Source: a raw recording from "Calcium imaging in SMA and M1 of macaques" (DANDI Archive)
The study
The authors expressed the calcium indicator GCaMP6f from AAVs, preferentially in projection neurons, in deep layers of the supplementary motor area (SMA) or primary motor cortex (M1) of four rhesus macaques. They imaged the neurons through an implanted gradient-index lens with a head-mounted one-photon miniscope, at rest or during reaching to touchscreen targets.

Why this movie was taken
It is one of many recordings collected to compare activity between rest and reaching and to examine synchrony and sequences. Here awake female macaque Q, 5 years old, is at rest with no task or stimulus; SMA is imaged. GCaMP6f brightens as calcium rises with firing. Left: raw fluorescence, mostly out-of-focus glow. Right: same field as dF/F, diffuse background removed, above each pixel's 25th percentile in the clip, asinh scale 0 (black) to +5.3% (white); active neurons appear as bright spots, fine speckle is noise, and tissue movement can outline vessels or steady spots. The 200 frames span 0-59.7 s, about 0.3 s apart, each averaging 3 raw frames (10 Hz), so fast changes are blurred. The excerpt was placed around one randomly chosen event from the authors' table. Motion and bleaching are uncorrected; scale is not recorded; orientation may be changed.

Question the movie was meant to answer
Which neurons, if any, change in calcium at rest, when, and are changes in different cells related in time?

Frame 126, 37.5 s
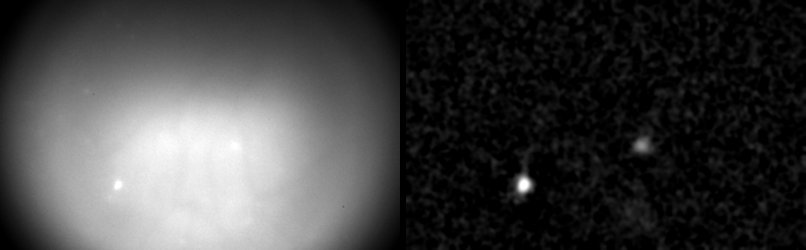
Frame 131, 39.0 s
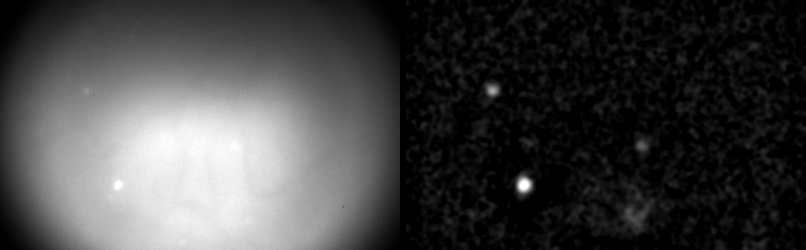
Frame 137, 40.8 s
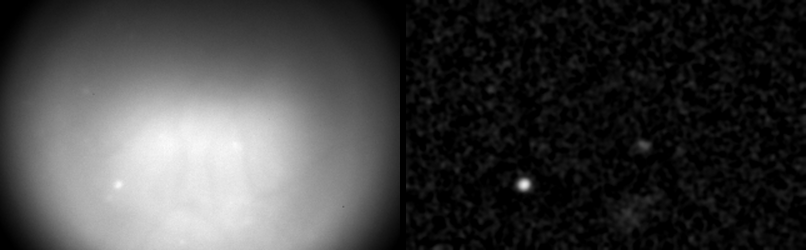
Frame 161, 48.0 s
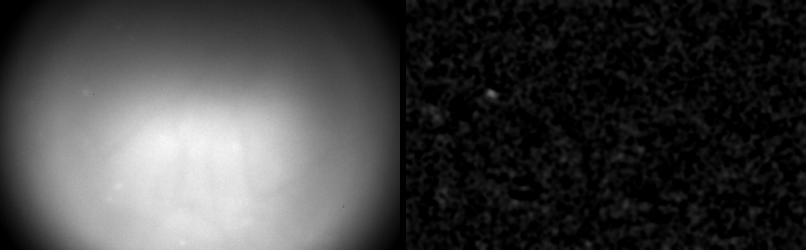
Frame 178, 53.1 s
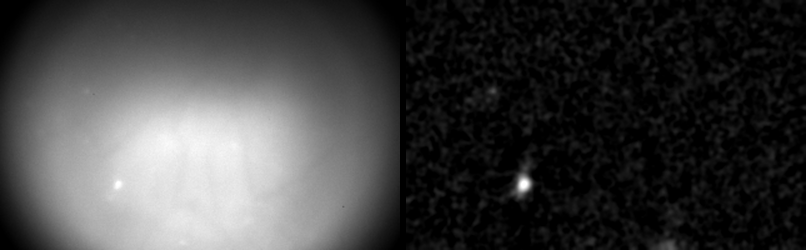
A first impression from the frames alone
A dendrite-like extension lights up only around the onset of strong bursts, not for as long as the soma is bright. Seen: an extension on the same side appears at 37.5, 52.8-53.1 and 59.1 s. It is already long at 52.8 s, before the soma peaks, yet is absent at 39.0 s while the soma still saturates the display. Established: scattered soma light should follow soma brightness, and thin processes usually clear calcium faster. Inference: this is probably an apical or proximal dendrite, engaged by dense spiking or strong input at burst onset. The burst near 1.5 s shows only a detached oblique streak, so dendritic engagement may vary between bursts, or that streak may be movement. If real, a head-mounted one-photon miniscope is separating dendritic from somatic calcium in awake macaque SMA.

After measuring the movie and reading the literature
A neuron's branch brightens briefly at burst onset
In a resting macaque's motor cortex, a thin branch on one neuron (and, in a single burst, on a second) lit up for about a second as calcium rose and went dark while the cell body was still bright, as expected if thin dendrites clear calcium faster.

What could not be tested comes first: there is no native 10 Hz trace, axial-motion measure or anatomy here, so calling the structure a dendrite, and naming spikes and clearance as causes, is inference.

What is seen is firm for one neuron. A thin line runs upward from the bright cell left of centre. Against same-distance control sectors it is clear in 4 of 6 rises of the soma, marginal in the 1.5 s burst and below threshold at 27 s. In all 4 rises whose decay lies in the clip, the marginal one included, the line is gone 0.9-1.8 s after its peak while the soma keeps 38-76% of its signal. Matched for soma brightness, the line is bright on the way up and near zero on the way down, beyond any of 191 circular shifts. Noise is not perfectly behaved: one quiet frame reaches z 3.0, so only the larger events carry the claim.

Processing did not create this. The difference is in the raw panel without the spatial filter; the percentile baseline is constant in time; saturation affects the soma core, and an unsaturated rim was used. Three-frame averaging blurs timing, limiting the decay estimate to below about 0.5 s against 1.6-3.2 s for the soma, and removes any order of onset. Lateral motion was about 0.1 px at two main events and 0.2-0.3 px at others. The clip is 60 s around one chosen event, so it gives no frequency.

The first reader's selectivity claim fails: a small rise at 29.7 s has a clear process, and the early burst probably has one. The apparent lead at 52.8 s is what any fast-decaying signal shows.

It is not general on this evidence. One other of five measured main-movie cells shows it, in one event: its side process falls from 0.58 to 0.05 while its unsaturated rim is at 69%. Three show no convincing process. None of 5 other movies is a clean repeat. The same monkey's reaching movie shows an unmistakable trunk with branches, but the soma is clipped and the trunk's decay is similar to the soma's later decay; about half of its ten measured cells fit a scaled copy.

The likeliest cause is ordinary spike-linked calcium in a proximal dendrite, cleared faster than in the soma. That contrast is already stated for awake mouse layer 5 (PMC6974354). The source paper excludes dendritic segments and, in the passages found, does not analyse them. Only the setting is new: macaque SMA through a one-photon miniscope. A threefold spread in process-to-soma ratio is a lead, not a finding.

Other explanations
1. Soma halo: should be a fixed fraction of soma light and isotropic; ratio 0.081 vs -0.010, and angle-specific. 0.02.
2. Filter surround hiding a lasting process: effect is present in the unfiltered raw panel with same-radius controls at matched soma brightness. 0.03.
3. Motion or defocus: lateral shift small at two main events, 0.2-0.3 px at two others; axial motion untested. 0.05.
4. Process of another synchronous cell, or an axon: line converges on the soma; cannot be excluded without tracing. 0.07.
5. Dendritic plateau or strong input selectively at burst onset: the clear process at the small 29.7 s rise argues against strong-burst selectivity, and candidate process-only frames showed nothing linear. Peak ratios of 0.047-0.164 over five events leave room, but the first burst starts from raised calcium, which biases its ratio. 0.1.
6. True dendritic lead: at frame 177 the process is near 0.87 of peak and soma rim near half, but a fast-decaying signal does this without leading. Not testable at 0.3 s.

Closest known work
Nearest: PMC6974354 (passages opened), awake mouse V1 layer 5, two-photon GCaMP6s: states that rise and decay were slower in the soma than in dendrites, with highly coupled transients. Same phenomenon; what is left as new is only the setting (macaque SMA, one-photon miniscope through a lens, GCaMP6f).
PMC8211867 (passages opened): two-photon apical dendrites in macaque PMd/M1; no same-cell soma-versus-process timing in the passages read.
PMC5504123 (passages opened): back-propagating spikes raise calcium in rat layer 5 basal dendrites in slices; supports mechanism.
PMC8329299 (passages opened): commentary on macaque miniscope imaging; the underlying Bollimunta 2021 paper was not opened and could show dendrites.
PMC8382832 (passages opened): macaque V1 microendoscopy; no match in passages.

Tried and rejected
Phase correlation failed for a software reason and was replaced by a validated Lucas-Kanade shift. The 26-cell search chooses its angle on onset frames, so its onset values are biased upward; no held-out test was run. It picked the lower neighbour for the main cell and gave a contrary result in rec_16120175 at (300, 212): 0.041 at onset, 0.287 in decay, source not identified. In rec_16120180 (304,178) onset 0.143 vs decay 0.069 at equal soma brightness favours brief processes but has one onset run and chosen angle, so is not counted. In rec_16120162 cell (334,197) 0.137 vs 0.002 rests on 4 onset and 4 decay frames; vessel-edge streaks in that movie show movement. An earlier statement that the second cell keeps over 80% at frame 58 used a clipped measure; the unsaturated rim gives 69%. Trace bumps at 13, 22.5, 49 and 51 s: frames near the last three show no linear process; 13 s was not viewed.

